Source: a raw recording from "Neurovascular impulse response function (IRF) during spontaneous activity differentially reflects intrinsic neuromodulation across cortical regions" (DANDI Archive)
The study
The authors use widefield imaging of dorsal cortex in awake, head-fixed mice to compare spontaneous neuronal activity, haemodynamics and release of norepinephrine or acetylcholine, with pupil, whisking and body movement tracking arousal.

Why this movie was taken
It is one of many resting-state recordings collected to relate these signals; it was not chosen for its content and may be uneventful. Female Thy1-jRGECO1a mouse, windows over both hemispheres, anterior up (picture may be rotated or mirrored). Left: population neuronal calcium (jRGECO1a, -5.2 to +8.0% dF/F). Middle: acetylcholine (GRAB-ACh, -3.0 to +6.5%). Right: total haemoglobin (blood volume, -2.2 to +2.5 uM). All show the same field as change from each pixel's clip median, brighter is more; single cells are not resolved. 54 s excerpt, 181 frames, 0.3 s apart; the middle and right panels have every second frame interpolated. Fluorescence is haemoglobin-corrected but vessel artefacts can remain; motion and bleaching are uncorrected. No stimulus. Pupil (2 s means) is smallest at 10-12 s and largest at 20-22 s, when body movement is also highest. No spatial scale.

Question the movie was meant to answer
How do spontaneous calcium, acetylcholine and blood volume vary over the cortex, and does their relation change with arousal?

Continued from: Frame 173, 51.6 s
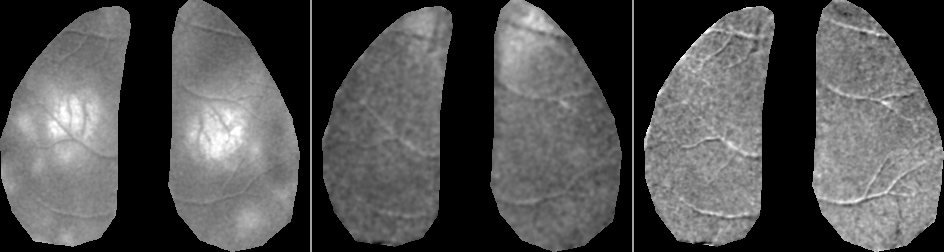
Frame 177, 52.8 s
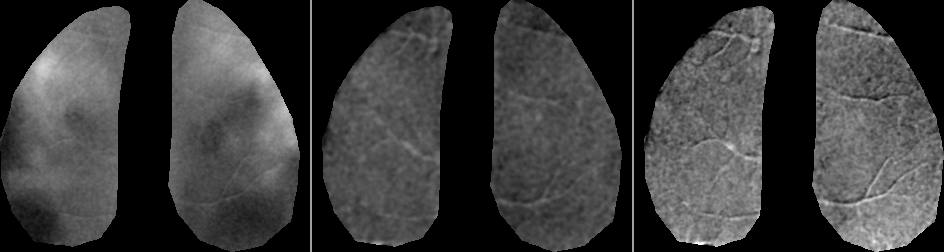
Pyramidal populations end the limb volley within 0.3 s and pass activity outward, first to far-lateral cortex on both sides at 52.5 s, then to anterolateral cortex by 52.8 s, probably face or whisker sensorimotor areas. The limb patches stay modestly below their median. This supports coordinated limb and face input or corticocortical spread. The hemispheres differ along the way: one far-lateral area is deeply quiet, briefly active, then quiet again, while its partner remains active.

Posterior cortex quietens in one hemisphere first, then in both by 52.8 s, again opposite to lateral activity. Volleys therefore need not end with quiet anterolateral and active posterior cortex, as my 49.8 s note suggested; this ending is nearly the reverse.

Frontal acetylcholine loses its surge by 52.2 s and is lowest at 52.8 s, suggesting a brief basal forebrain pulse. Frontal blood volume also falls, so artefact may deepen the loss. Blood volume is raised posteriorly where calcium is low, showing no simple instantaneous coupling, though lagged dilation from earlier activity remains possible.

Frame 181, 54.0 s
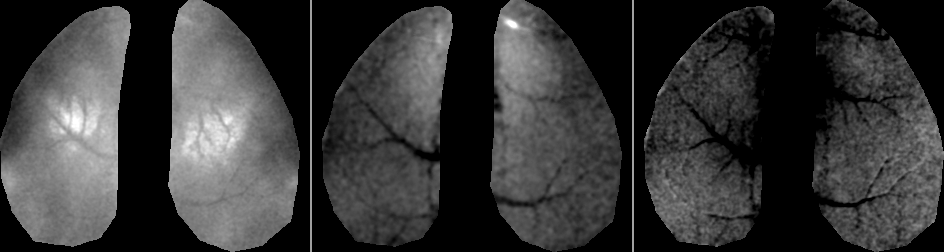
Pyramidal populations pass through a new sequence that ends in a strong paired limb volley. Anterolateral activity collapses by 53.1 s, first and deepest in one hemisphere, and by 53.4 s a mirrored anterior and lateral quiet surrounds paired posterolateral foci. Frontal cortex, more in one hemisphere, and far-lateral cortex on both sides then rise at 53.7 s while limb patches remain low, before both patches ignite within 0.3 s to about 5%, amid a broad rise that spares lateral cortex. Frontal motor drive, followed by limb feedback, is plausible, although movement averages only 6.0 mV over the 2 s before this last frame, so any bout is just beginning. Because lateral activity leads here, as at 4.2, 34.2 and 39.9 s, my picture of limb volleys passing activity outward is not a fixed order.

Frontal acetylcholine climbs from its low at 53.4 s to clearly raised at 54.0 s, fitting phasic basal forebrain release; interpolation prevents ordering it against frontal calcium. Blood volume drops broadly and most along large vessels, again suggesting compression or emptying. Acetylcholine vessels darken with it while frontal tissue brightens, so real release remains likely; any dilation from this volley would fall after the clip.

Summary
Pyramidal populations in this resting cortex work as mirrored regional networks under a shared neuromodulator and blood supply. Paired patches, probably limb somatosensory cortex, fire abrupt volleys lasting about 0.3-1 s (0.6, 4.5, 6.0, 8.1, 10.8, 12.9, 19.2-21.0, 21.9, 34.5, 36.3, 38.4, 40.2, 46.5-47.4, 50.1, 51.6 and 54.0 s). Between them, activity moves through lateral and posterior cortex, sometimes in alternation (27.0-28.2, 43.8-46.2 s). Shared thalamic or callosal drive probably links the hemispheres, but one-sided activity (12.0-12.3, 37.5, 48.6 s) shows they can separate.

Acetylcholine varies most in frontal cortex, probably through basal forebrain release. It surges from 19.2 s, stays raised through the movement and pupil peak, and falls to a low by 24.0 s. Briefer pulses accompany most volleys.

Blood volume changes mostly diffusely. Its fastest swings, strongest along large vessels, probably reflect compression, emptying or motion. Slower changes look vascular: posterior cortex and lateral branches fill at about 21 s, after posterior calcium peaks at 19.8 s, and limb cortex gains 0.1-0.3 uM over its surround after the 20-22 s bout.

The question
The movie answers partly. Calcium is regional, often mirrored and fast; acetylcholine is broader and frontally weighted; blood volume is the most diffuse. Limb calcium and frontal acetylcholine rise and fall together (r about 0.8 in measured frames), but acetylcholine can surge with little limb activity (24.6, 31.8 s), a weak volley can occur without it (41.7 s), and posterior calcium can rise while it is low (42.6 s). Whole-cortex blood volume follows calcium best at about 0.6 s (r about 0.5), but only weakly outside the main bout; limb surplus follows limb calcium by about 0.9-1.5 s (r about 0.4).

Over 2 s means, both limb calcium and frontal acetylcholine follow body movement and whisking (r about 0.7); pupil relates moderately to acetylcholine (0.5) and weakly to calcium (0.2). The stillest periods (2-4, 32-34, 42-46 s) contain no strong volley. The change of acetylcholine per change of limb calcium is about the same at low and high pupil or movement, so arousal mainly sets how often and how strongly both occur; this clip gives no evidence that it alters their coupling. Motion, interpolation and residual haemoglobin limit finer timing.

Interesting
1. Anterolateral cortex repeatedly falls into mirrored quiet (24.0, 39.0, 42.6, 49.8, 53.4 s), often just after volleys, with posterior cortex sometimes active (42.6, 49.8 s) and sometimes low (24.0, 53.4 s). It could involve inhibition or lost thalamic drive. Moderately sure of the pattern, unsure of the cause. Test by aligning many runs to movement offset and recording interneurons and thalamus.

2. Frontal acetylcholine rises before some limb volleys (18.6 before 19.2 s; 45.0 before 46.5 s, mainly in one hemisphere). Basal forebrain drive may set excitability rather than follow limb activity. Low to moderate confidence; test with uninterpolated imaging, a ligand-insensitive sensor and basal forebrain silencing.

3. Far-lateral activity follows limb volleys at 40.5 and 42.0-42.3 s but precedes them at 4.2, 34.2, 39.9 and 53.7 s. Limb and face areas may share a movement programme without fixed order. Moderately sure of the order, unsure of the cause; test with limb and whisker video, then local silencing.

